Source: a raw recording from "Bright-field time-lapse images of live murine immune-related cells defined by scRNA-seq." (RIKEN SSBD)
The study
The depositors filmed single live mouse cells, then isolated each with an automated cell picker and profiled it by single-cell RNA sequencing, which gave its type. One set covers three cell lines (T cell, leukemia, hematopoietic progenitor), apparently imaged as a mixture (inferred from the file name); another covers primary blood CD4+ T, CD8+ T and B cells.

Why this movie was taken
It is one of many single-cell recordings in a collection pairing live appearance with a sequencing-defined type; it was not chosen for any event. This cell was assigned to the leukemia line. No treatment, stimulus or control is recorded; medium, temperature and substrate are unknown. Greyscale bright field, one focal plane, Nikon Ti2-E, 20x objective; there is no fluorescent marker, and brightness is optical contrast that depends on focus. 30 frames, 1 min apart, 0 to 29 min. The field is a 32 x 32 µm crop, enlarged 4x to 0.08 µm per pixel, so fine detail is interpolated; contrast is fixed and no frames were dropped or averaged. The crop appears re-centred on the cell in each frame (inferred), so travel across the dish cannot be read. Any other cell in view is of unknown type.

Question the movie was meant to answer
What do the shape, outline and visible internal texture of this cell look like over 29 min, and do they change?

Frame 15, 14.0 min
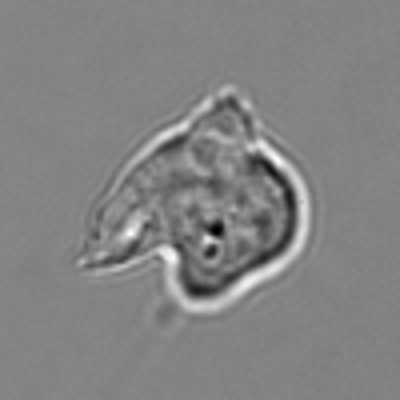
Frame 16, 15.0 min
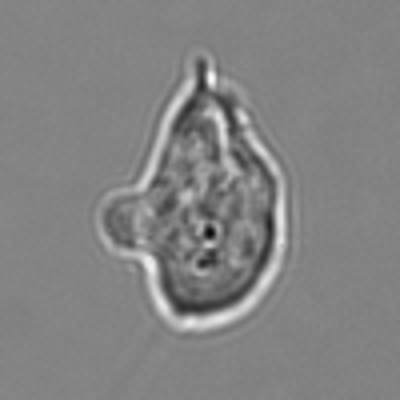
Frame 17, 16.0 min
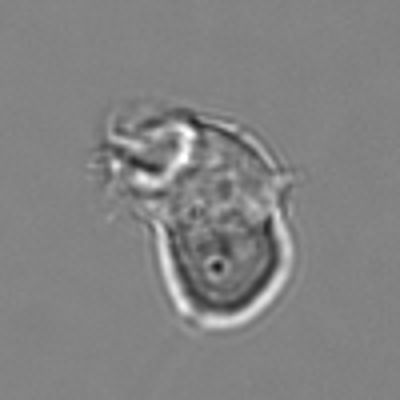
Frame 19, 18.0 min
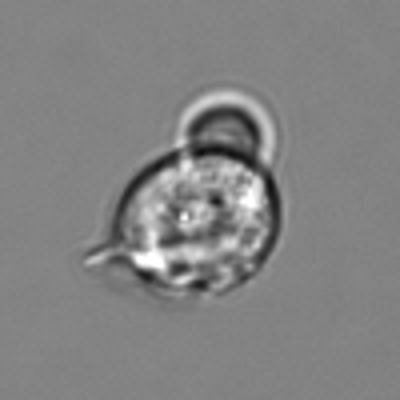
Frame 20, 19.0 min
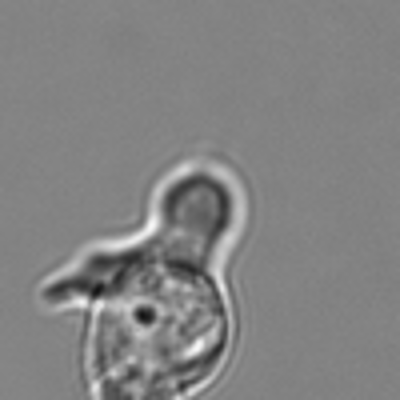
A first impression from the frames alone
Front and rear apparently swap within one minute, with a 20 µm jump. Seen: the dome faces the old rear at 17 min. At 18 min a round body lies about 20 µm away on the old rear side, with a dome on the former front side, and by 19 min it crawls away from that dome. Inference: the old rear yielded and polarity reversed without a visible U-turn. The step is about twice any earlier one, so passive displacement after detachment, tumbling, or a crop switch to another cell remain possible. Return near the outward path and two similar granules afterwards favour one cell.

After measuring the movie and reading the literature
Crawling leukemia cell flips and backtracks within a minute
In one event in one mouse leukemia cell, the cell body moved about 20 µm to the other side of its rear knob between two one-minute frames and then went back along its own path; whether it was rewired, pulled, or partly carried by flow is untested.

What could not be tested comes first: there is no uncropped field, no marker, no neighbouring particle and one frame per minute, so the cause of this single event is untested. The test of whether the background pattern belongs to the dish or the camera was inconclusive.

What is seen is clear. A leukemia-line cell crawled towards the top of the field for about 17 minutes, ruffled front ahead, smooth round knob behind, thin fibres trailing from the knob. The crop follows the cell, but fixed background speckle lets the crops be registered. The cell slows from about 10 to about 2 µm per minute. Between 17 and 18 min the body centroid moves 19.7 µm towards the old rear, about twice any other step of this cell and 1.4 times the largest in the other movies. Separate background strips agree on the shift. Re-centred cropping cannot itself produce the flip, though it hides most of the old position in the next frame. Enlargement does not matter at this scale, and nothing was averaged or dropped.

The body lay 5.7 µm above the knob before and 5.9 µm below it afterwards. In that frame alone of 30 its interior is brighter than background, as if rounded or lifted. The knob itself moved 9 µm after near-rest, so it was not a fixed pivot. The cell then retraced its outbound path within 3.4 µm for seven frames, slowing to 1-3 µm per minute. Its new tail is collinear with the earlier fibres to about 0.6 µm, though the two segments do not overlap.

I read this as one cell that lost its front grip and slid or swung back past its rear knob (inference, about 45%). Against it: no shortening fibre is seen ahead of the cell. Active repolarisation is nearly as likely (35%), and flow carrying a loosened cell is not excluded (12%). A switch to another cell is unlikely but not excluded (8%). 'The old rear yielded' is not shown, since a knob is at the rear throughout.

The full event occurs in 0 of 5 other movies. One leukemia cell of three looks similar by eye with small steps.

The record has no paper. The nearest result opened is the reversal of stimulated HL60 cells within about 27 s; sudden recoil after adhesion failure is known in mesenchymal cells. What is left is one unstimulated instance with a retraced path: a new case of known behaviour, not a new mechanism.

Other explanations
1. Active repolarisation, about 35%. For: net direction reverses, ruffles then lie opposite the knob and crawling continues. Against: the frame-19 body is round with no broad front. The test needed (seconds per frame, myosin II and F-actin) cannot be run.
2. Crop switched to another cell, about 8%. For: the frame-19 crop does not cover most of the old cell's position, and a second cell could have waited below the frame-18 crop; the granule identity check failed as a measurement. Against: no second cell in crops of frames 13-20; the old rear is gone from its place; similar knob and size (190 and 169 µm²); collinear fibre and retraced path.
3. Flow or stage shift adding to the distance, about 12%. For: whether the speckle belongs to the dish or the camera was tested and is inconclusive; the rounded, lifted body would be easily carried; no free particle to compare. Against a stage shift: it cannot flip the knob, and 22 µm would move the fibre line ~11 µm sideways whereas the lines agree to ~0.6 µm, if they are related; the same-plate movie shifts only -2, 0 px at 18-19, though shared field and timing are unknown.
4. Splice or decoding artefact: rejected; speckle and a dark background spot persist across the jump.

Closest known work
Nearest: PMC8595366 (passages opened). Neutrophil-like HL60 cells in channels reverse under optogenetic stimulation; direction flips 27 s after stimulation, before Cdc42 polarity; mostly weakly polarised, slow cells; rear myosin II resists. It also says polarised neutrophils often make U-turns. Same: leukocyte reversal within a minute, after slowing. Different: stimulated, confined, human line, reporter; in the passages read, no body flip about a rear knob and no trailing fibre. Left as new: one unstimulated instance in a mouse leukemia line on an open field, with the path retraced.
PMC6414652 (passages opened): slingshot migration, adhesion failure then sudden recoil. Different: mesenchymal cells, forward motion, energy stored in matrix fibres.
PMC7349263 (opened for three words, no match): leukemia cell motility.
PMC7010256, PMC2808253, PMC3808352 (search openings only): uropod polarity or retraction; no such flip in the text seen.

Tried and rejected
- Camera- versus dish-fixed speckle: inconclusive.
- Automatic granule detection for identity: too many false minima; not used as evidence.
- Fixed pivot about an anchored knob: rejected, the knob moved 9.1 µm.
- Fibre as permanent dish scratch: not supported, no ridge on that segment at frame 13.
- Following the fibre across frames 18-20: hidden by the cell or too faint.
- Frames 1-2: not reliably linked, excluded.
- A >135° turn detector does not flag the event here, because the preceding step is small and sideways, yet it flags small-step jitter elsewhere; not used to count repeats.

